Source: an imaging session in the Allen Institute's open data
# Fast motion quiets a column of mouse visual cortex, while one thin band still reports its direction accurately

A high-contrast grating racing across the screen might be expected to excite the visual cortex. In this mouse it did the opposite. About half of 3,346 neurons fell below their resting level, and the tissue as a whole was more active when a grating was left out than during any kind of grating. Yet the direction of the racing pattern was not lost. Neurons in a thin band about 240 µm deep reported it almost without error. Forty micrometres lower, nearly nine neurons in ten were suppressed.

The mouse sat still for most of the hour, which exposed two other things. The column often pulsed about four times a second, especially in the second half of the session. And the sparse neurons of layer 1 became active just before the animal's small fidgets moved the wheel.

## The circuit and the experiment

Primary visual cortex receives signals from the eye by way of the thalamus, chiefly in layer 4 and the bottom of layer 3. Activity spreads from there through layers 2 and 3. Layer 1, at the surface, holds a scattering of inhibitory neurons among fibres arriving from distant parts of the brain.

This male mouse, six and a half months old, made the fast calcium indicator jGCaMP8s in neurons of all kinds. The indicator was tethered to ribosomes, which concentrates it in cell bodies. Excitatory and inhibitory cells cannot be told apart here, although most should be excitatory. A two-photon microscope recorded eight stacked planes, each 400 µm square, at nominal depths from 32 to 324 µm, 9.5 times a second for 63 minutes. Stacked cells almost never shared a signal, so double counting is negligible.

The session belongs to a project on learning, but it had no task and no reward. Gratings drifted in one of eight directions for two seconds, separated by one second of grey. Two blocks varied contrast from 5 to 80% at a drift rate of one cycle per second (1 Hz). Each was followed by a block that varied the rate from 1 to 15 Hz at 80% contrast, which spans 25 to 375 degrees per second. Bar width never changed, so speed and flicker rate cannot be separated. On 28 of 1,120 trials the grating was omitted. Six minutes of steady grey divided the session in half. The mouse never settled into running, and its wheel advanced less than a metre in all.

The standard results hold. At high contrast, 77% of neurons were tuned, meaning that their activity depended reliably on the grating's orientation or direction. The whole population identified direction on 93% of held-out trials even at 5% contrast. All measurements below come from this one session in one animal.

## Fast gratings suppress about half the neurons

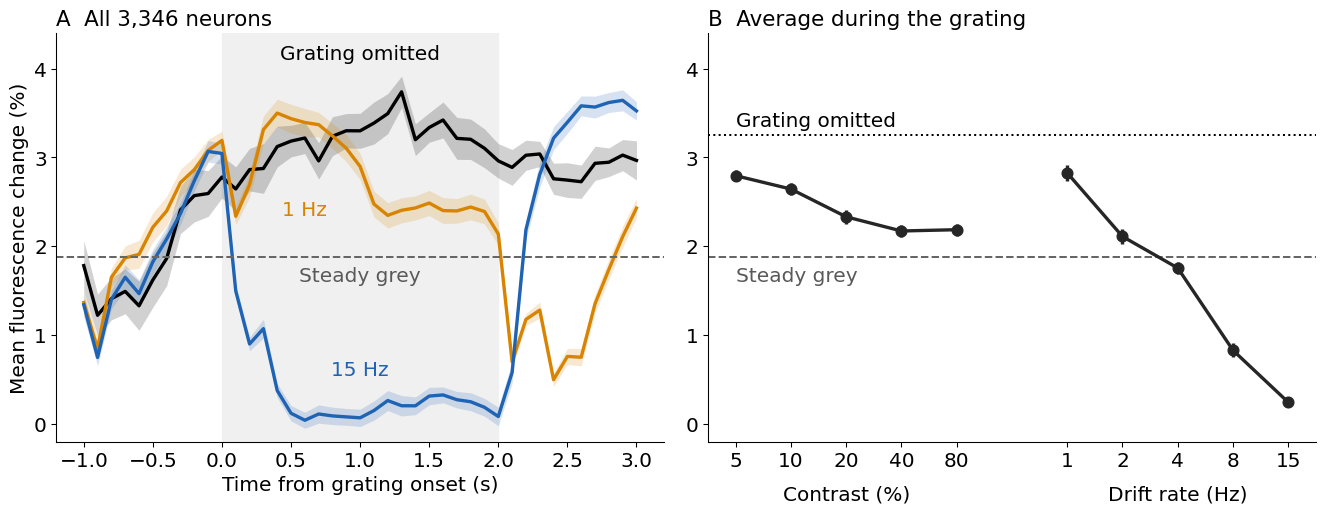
The average neuron's fluorescence sat 1.9% above its baseline during steady grey. It reached 2.8% during 1 Hz gratings in the drift-rate blocks. It then fell with every increase in speed, to 2.1% at 2 Hz, 1.8% at 4 Hz, 0.8% at 8 Hz and 0.2% at 15 Hz. These percentages are useful for comparison, but zero does not mean silence. Inferred calcium events at 15 Hz ran at about 45% of their steady-grey level.

At 15 Hz, 55% of neurons were suppressed, meaning that their activity averaged over directions lay reliably below both steady grey and omitted trials. Only 6% lay above both. A 1 Hz grating of the same contrast suppressed 10%. The effect was very dependable: on all 112 presentations at 15 Hz, the population average fell below its steady-grey level.

The suppression appeared in both halves of the session and on trials without any wheel movement. In the deeper planes it was half complete about 0.1 s after the grating appeared, too quickly for shadowing by dilating blood vessels. Some of it is shared with the glow from surrounding tissue, called neuropil. Subtracting that glow in full left 40% of neurons suppressed, and counting only inferred events left 31%.

Other work has traditionally put neurons that are suppressed by all gratings at 1 to 5% of visual cells, and identifies VIP interneurons as a major source of them in cortex (Millman and colleagues, 2020). Here too, only 5% were suppressed at every drift rate. The far wider suppression at high speed must reach well into the excitatory cells. One possible mechanism is that inhibition keeps up with fast stimuli after excitation has begun to fail. Fast-spiking interneurons are known to receive strong, rapid thalamic input and could do this. A fall in the thalamic input itself would look similar, and this recording cannot separate the two.

## The gaps between gratings are not rest

After a fast grating, activity shot past the resting level. After a slow, strong one it first dipped and only then climbed. About half a second into the gap, it stood at 3.4% after a 15 Hz grating and 0.8% after a 1 Hz grating. If the next grating was omitted, the population averaged about 3.3%, well above the 1.9% of steady grey. A quarter of all neurons were reliably more active on omitted trials than during steady grey (9% after full neuropil subtraction), and fewer than 1% were less active.

The choice of reference therefore changes the story for slow gratings. They lower the population's activity compared with an omission, yet raise it slightly compared with long rest. Within the contrast blocks, the column was more active at 5% contrast (2.8%) than at 80% (2.2%).

The climb does not look like surprise, since it showed no clear step at the moment the missing grating was due. It may be a rebound from inhibition, as neurons that were more suppressed tended to overshoot more, though loosely (rank correlation about 0.3). But deep suppression was not required: the seven omissions after slow, strong gratings reached 3.6%, and the five after 8 or 15 Hz gratings 3.8%. Steady grey also came in one long stretch, and lower alertness during it could account for part of the difference.

## A thin band keeps track of fast motion

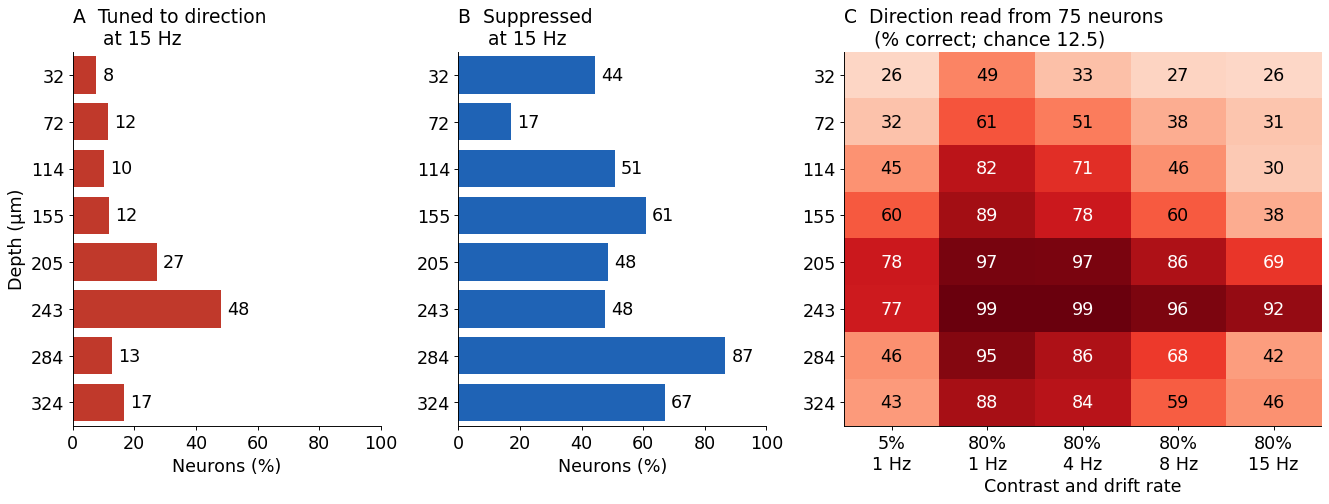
Slow motion was represented well through most of the column. Groups of 75 neurons from any plane between 114 and 324 µm identified the direction of a strong 1 Hz grating on 82 to 99% of held-out trials, where chance is 12.5%.

Speed eroded this ability at all but a narrow range of depths. At 15 Hz, 48% of neurons at 243 µm remained tuned, as did 27% at 205 µm. Everywhere else the figure was 8 to 17%. Seventy-five neurons at 243 µm still gave the right direction on 92% of trials, as often as all 3,346 neurons weighted equally. The same number managed 42% at 284 µm and 30% at 114 µm. The signal outside the band was thus weak but not absent, and the other six planes together reached about 70%.

Of the 156 tuned neurons that answered a 15 Hz grating with a rise of more than 10% in fluorescence, 121 lay at 205 or 243 µm. Many cells there actually preferred speed. Among strongly driven neurons at 243 µm, 43% responded best at 8 or 15 Hz, against under 10% at 114 µm and 13% at 284 µm. The same two planes were also the best at faint stimuli, identifying direction on 77 to 78% of trials at 5% contrast, when the next best managed about 60%.

Better image quality does not explain the band. Measurement noise at 243 µm matched that at 114, 155 and 324 µm. The peak survived full neuropil subtraction (45% tuned), restriction to cells of similar brightness (51%) and restriction to motionless trials (43%). It appeared in each half of the session.

In anaesthetised mice, the share of responsive neurons is known to nearly double from upper layer 2 to layer 4 (O'Herron and colleagues, 2020). The pattern here is sharper: for fast or faint motion, sensitivity peaks and then drops within 40 µm. One guess is that these neurons receive direct input from thalamic cells that are both fast and sensitive to low contrast, strong enough to overcome whatever quiets their neighbours.

## Directly beneath it lies the most suppressed band

At 284 µm, 87% of neurons were suppressed by 15 Hz gratings, compared with 48% at 243 µm and 17% at 72 µm. After full neuropil subtraction the figure was still about 70%, the highest of any plane. These cells also overshot most often, with 45% exceeding their steady-grey level on omitted trials.

They also had more activity to lose, producing about twice as many calcium events at rest as neurons at 114 to 205 µm. Across the column, suppression was detectable in 85% of the busiest quarter of neurons but only 13% of the quietest. Resting activity explains only part of the band, however, since equally busy neurons in other planes were suppressed in about 65% of cases.

The suppressed cells were good visual neurons, and 63% were tuned at 1 Hz. This plane also had the largest share of neurons whose activity rose and fell with each passing bar of a slow grating: 82%, against 24% at 72 µm. Both bands describe slow motion, but at high speed the upper one goes on signalling while the lower one largely shuts down.

The suppressed band crossed the imaging planes at a slant of about six degrees. At 243 µm, suppression fell from 61% of neurons on one side of the field to 33% on the other. At 324 µm the gradient ran the opposite way, from 42% to 87%. A tilted sheet of tissue would produce exactly this reversal, whereas a fault confined to one plane would not. The two bands were centred about 60 µm apart. Each was roughly 50 µm thick, although planes 40 µm apart measure thickness poorly.

Which layers are these? Following individual bars is typical of neurons close to the thalamic input. Cell bodies also became larger and sparser at 324 µm, as expected on entering layer 5. The suppressed band is therefore probably layer 4, and the fast band its upper edge or the bottom of layer 3. This is an inference. The depths are shallower than those usually given for layer 4, and no anatomical marker confirms them.

## A four-per-second rhythm strengthens after the pause

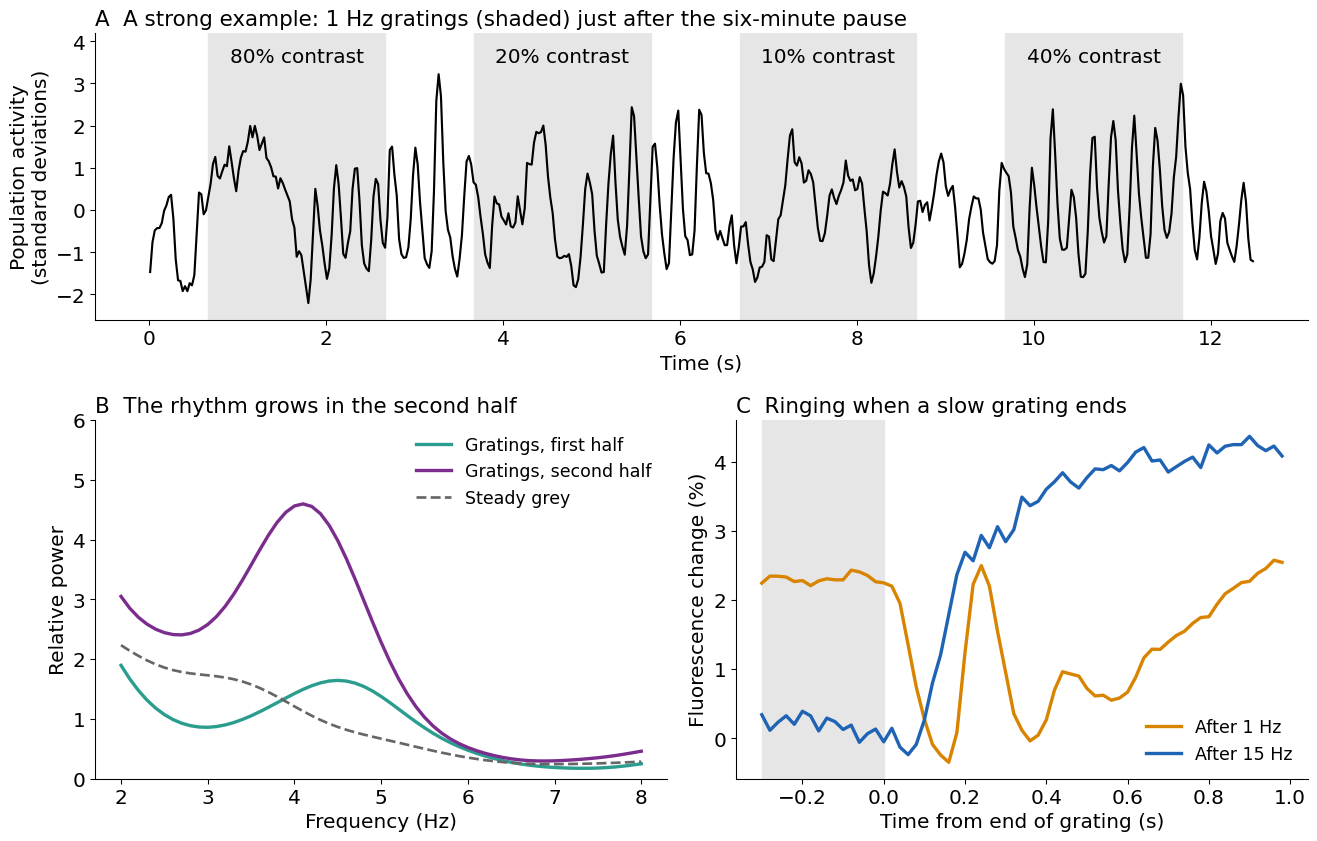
During slow, strong gratings, the population often broke into waves at about 4 Hz, four times faster than the bars passed. The four deepest planes were scanned in turn, so together they resolve this rhythm well. Steady grey produced no comparable peak.

In the second half of the session, power between 3 and 6 Hz during these gratings was 2.4 times that in the first, and the peak slowed from 4.5 to 4.1 Hz. The change was closer to a step than a steady climb. Power did not grow through the first half, crept up during the six-minute pause and was high as soon as gratings resumed. It rose on omitted trials too, which points to a change in the state of the circuit.

The end of a slow grating set the column ringing on a fixed schedule. Activity dropped to a trough at 0.16 s, peaked at 0.24 s, dropped again at 0.36 s and peaked weakly at 0.44 s. After a 15 Hz grating it recovered with no such ringing.

Breathing can shake the brain at similar frequencies, but these waves behaved like neural activity. In the second half, most neurons rose and fell in step with the other planes, and almost none went against them, even after full neuropil subtraction. Shaking should brighten some cells and dim others. Strongly tuned neurons also oscillated about four times as much during their preferred grating as during one at right angles.

The rhythm went with weaker visual signalling. Among motionless trials, tuned responses were 17 to 20% smaller in the most rhythmic third than in the least rhythmic third. When the mouse moved, the rhythm's power was about 60% lower.

Electrical recordings have described visually evoked 3 to 5 Hz oscillations that reduce responsiveness (Einstein and colleagues, 2017), and have tied such rhythms to the loop between thalamus and cortex (Nestvogel and McCormick, 2022). That loop is a plausible source here. Why the rhythm strengthened is open. Drowsiness is one candidate, but the mouse moved on more trials in the second half (19%) than in the first (11%). Familiar stimuli are also known to induce a similar rhythm, possibly within the cortex itself (Gao and colleagues, 2021). Without a pupil measurement, neither explanation can be settled.

## Layer 1 stirs before the wheel moves

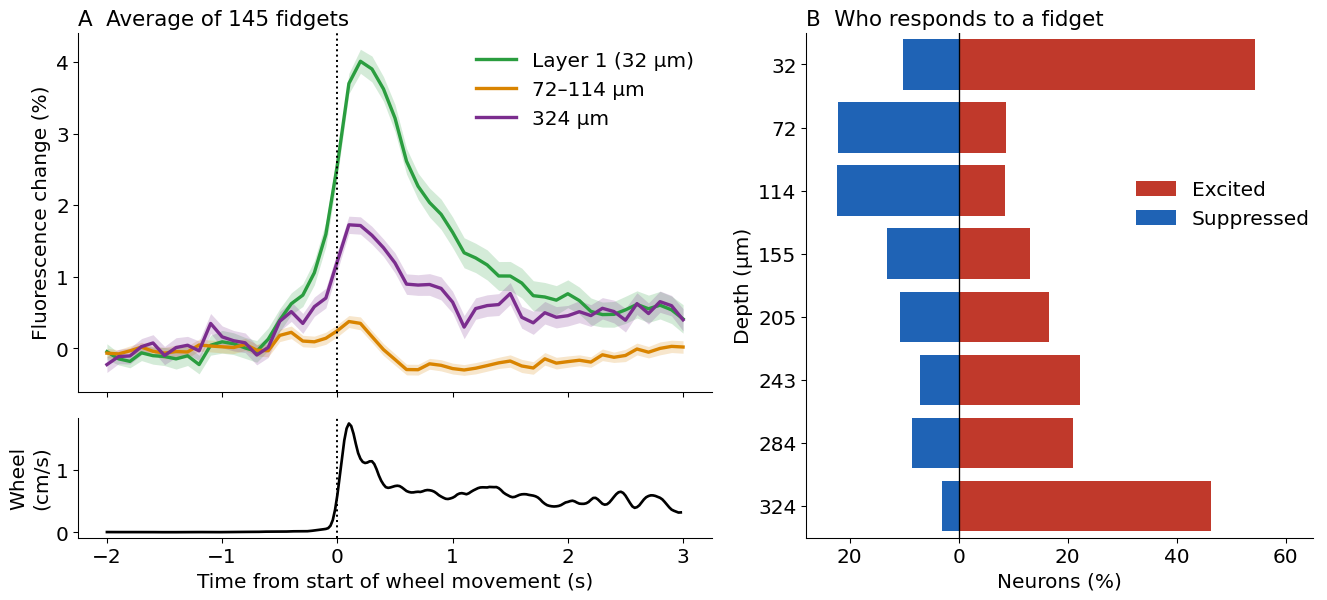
The mouse made 145 fidgets that followed at least three seconds of stillness. A typical one rocked the wheel by less than a centimetre. Even so, 43 of the 79 neurons in layer 1 (54%) were excited, beyond what the gratings accounted for. Randomly shifted times gave fewer than 1%, and neuropil subtraction left 51%.

Their average activity began to rise about 0.4 s before the fidget and peaked 0.2 s after it started. Timed from the very first twitch of a completely motionless wheel, the lead was about 0.2 s. It is a lead over the wheel only, since whisking or a change of posture may have come earlier.

Immediately below layer 1 the balance reversed. At 72 and 114 µm, 22% of neurons were suppressed and only 8 to 9% excited. With greater depth it swung back, until at 324 µm 46% were excited and 3% suppressed. Those deep neurons also rose before the movement, so the early signal is not exclusive to layer 1. Across the column, tuned responses were 39% larger on trials with movement than on still trials.

Layer 1 neurons are known to be inhibitory and to receive arousal-related and long-range input. Such input probably arrives as the movement is being prepared. The dip in upper layer 2, which developed after layer 1 had peaked, would fit inhibition spreading down from these cells, but the connection itself is a guess.

## Tuned responses adapt but do not wear out

In about 800 strongly tuned neurons, the advantage of the preferred direction over perpendicular ones looked 14% larger in the second half of a slow grating than in the first. That rise reflects the build-up of the calcium signal. Allowing for its decay over 0.3 to 0.4 s, the response fell by 10 to 20%, and inferred events fell by nearly 40%. Recovery seems quick, because showing the same direction twice in a row did not measurably weaken the second response.

Longer context mattered too. The same 80% grating at 1 Hz drew a 25% larger tuned response in the drift-rate blocks than in the contrast blocks, and a higher population average (2.8% against 2.2%). One guess is that neurons adapt to slow drift when every grating moves at that rate, although the order of the blocks never varied.

Over the hour, the tuned signal grew by 7% from the first half to the second, and these neurons' tuning curves kept their shape (median correlation 0.97). The plane of focus shifted by only about 2 µm or less.

## Sideways distance says little about tuning

Against the sharp organisation in depth, there was almost no map across the surface. Direction tuning curves correlated at 0.10 for neurons less than 15 µm apart, and at about 0.02 beyond 60 µm. A neuron's own curve repeated at 0.91. Cells stacked in adjacent planes were slightly more alike than chance, as tiny columns would predict. That excess largely vanished with full neuropil subtraction, and the likeness of touching neighbours halved, so shared light may explain much of both.

Trial-to-trial fluctuations were shared weakly but widely. They correlated at 0.08 for neurons about 20 µm apart, 0.06 beyond 250 µm, and about 0.05 between distant planes, or half as much or less after full neuropil subtraction. Similarly tuned pairs shared nearly twice as much as oppositely tuned pairs (0.076 against 0.041). This fits the established picture of mouse cortex, in which intermingled neurons connect according to preference while all of them feel the same changes of state. In this column, a neuron's position across the surface said little about its favourite direction, whereas 40 µm of depth said a great deal about whether it could follow fast motion.

